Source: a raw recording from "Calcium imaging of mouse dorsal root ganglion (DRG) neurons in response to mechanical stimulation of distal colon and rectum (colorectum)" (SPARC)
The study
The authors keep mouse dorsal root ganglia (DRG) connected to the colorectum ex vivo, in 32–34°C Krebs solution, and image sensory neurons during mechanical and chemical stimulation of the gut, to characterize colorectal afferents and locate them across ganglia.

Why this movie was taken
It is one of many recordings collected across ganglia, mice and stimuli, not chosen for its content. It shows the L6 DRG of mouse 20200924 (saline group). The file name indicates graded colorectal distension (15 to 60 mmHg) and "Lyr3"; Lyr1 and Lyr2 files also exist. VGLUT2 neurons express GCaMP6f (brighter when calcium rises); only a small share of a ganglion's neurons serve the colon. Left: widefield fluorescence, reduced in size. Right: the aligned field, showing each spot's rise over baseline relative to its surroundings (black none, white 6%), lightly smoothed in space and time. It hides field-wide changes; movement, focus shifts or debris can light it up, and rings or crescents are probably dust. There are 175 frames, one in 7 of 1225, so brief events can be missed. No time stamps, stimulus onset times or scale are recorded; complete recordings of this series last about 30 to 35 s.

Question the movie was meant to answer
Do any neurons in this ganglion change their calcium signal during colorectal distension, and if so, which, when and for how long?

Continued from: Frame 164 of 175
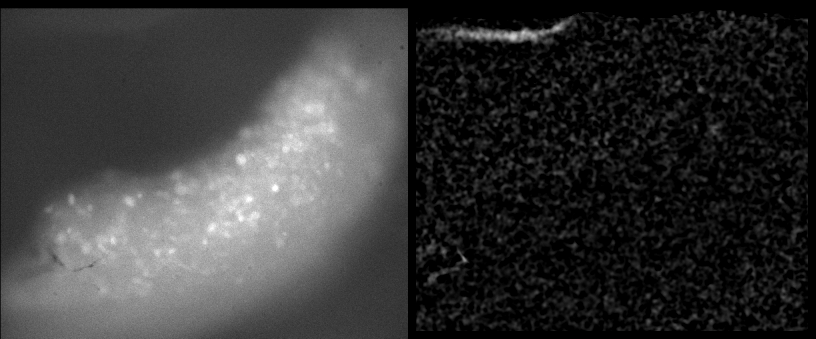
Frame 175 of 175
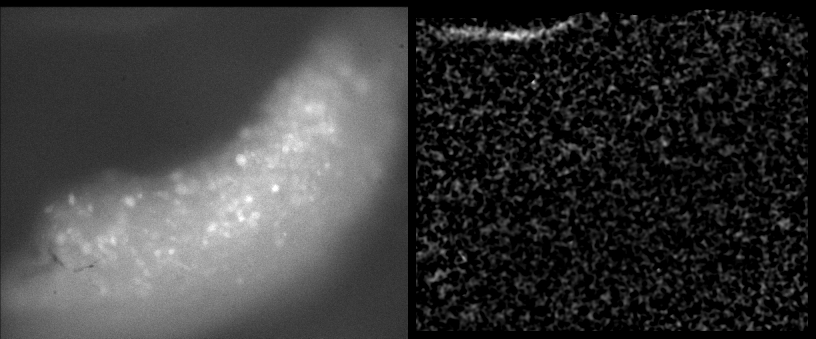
No neuron starts a sustained calcium response in these last two seconds or so. The remnant of the upper-arm neuron's weak rise sinks into the background within about 0.4 s, as expected once firing slows and calcium is cleared, and the soma is quiet at the end. The neuron beside the dark fibre brightens once more by about 2% for two frames just before the recording stops, without a slide. That looks like one last short transient, though it is barely above the noise. The streaks at the tissue edge persist on their own time course, and the coarser grain in the last frame is probably noise, with fewer frames left to smooth over.

Across the recording, three neurons give credible calcium signals. The one beside the dark fibre was silent until the ganglion first slid and then fired discrete transients about a second apart, so it is the best candidate for a colonic afferent. The far upper-arm neuron gave the largest rise, and the other upper-arm neuron two slow ones. Their timing fits spontaneous firing at least as well. The group brightening was mostly movement.

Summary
The L6 ganglion houses sensory somata whose peripheral axons reach various targets, a few in the colorectum. Spikes invading a soma admit calcium, which brightens GCaMP6f until calcium is cleared. Times assume a 30–35 s recording.

The ganglion is displaced four times, each for about 4.5 s and each further than the last (frames 8–31, 40–64, 73–96 and 106–129). This matches four 5 s pressure steps as used earlier in this preparation [PMC6513768], so the slides probably mark distension. A small soma beside the dark fibre fires discrete transients about a second apart during the first two steps and the gap between them. An upper-arm soma rises slowly at about 8–13 s and again at about 27–31 s. A third neuron, far up the upper arm, climbs late in the third step and fades after it. Somata along the concave margin brighten in proportion to displacement, with dark-centred rings elsewhere, so that group signal is movement or focus.

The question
Partly. Three neurons change their calcium signal. (1) The soma beside the dark fibre shows rises of a few percent near frames 19, 24, 30, 44, 50, 56 and 66, each lasting about half a second to a second, and weaker ones near 97, 107, 127 and 173. It is quiet before the first slide. In two companion recordings from other planes of this ganglion, the same soma lights up strongly within a few frames of the first slide, even though that slide comes later in one of them. It is the best candidate for a colonic afferent, with moderate confidence, because it also fires between and after steps. (2) The far upper-arm soma is raised in frames 83–103, peaking near 97, with a small rise at 106–110. In one companion recording it flares before any slide, so spontaneous firing is at least as likely. (3) The other upper-arm soma is raised in frames 45–70 and weakly in 145–165; its second rise follows all four steps, which favours spontaneous firing. The group brightening (frames 106–130) does not count as a response. Pressure is not recorded, and movement and skipped frames could hide other responses.

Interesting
1. The ganglion's position is probably a crude pressure record. The four holds are equal in length and growing in size, and companion recordings, including one from another mouse, share most of their slide times to within a frame or two. Exact pressures are unknown. Synchronised pressure recording, and distension after slackening the nerve, would test it.

2. The neuron beside the dark fibre fires in the smaller displacements and almost stops in the larger ones. It could adapt, respond to changes in gut tension, or be carried out of focus by the larger displacements. My confidence is low. Repeated equal steps, traction without filling and cutting the gut nerve would separate these.

3. The active cells are not the brightest somata: one is dim beside a fibre, and one lies in a blurred margin and looks sharper in another plane. Resting brightness may therefore be a poor guide to activity, and one focal plane may miss afferents. My confidence is moderate. Volumetric imaging with colonic retrograde tracing would test it.

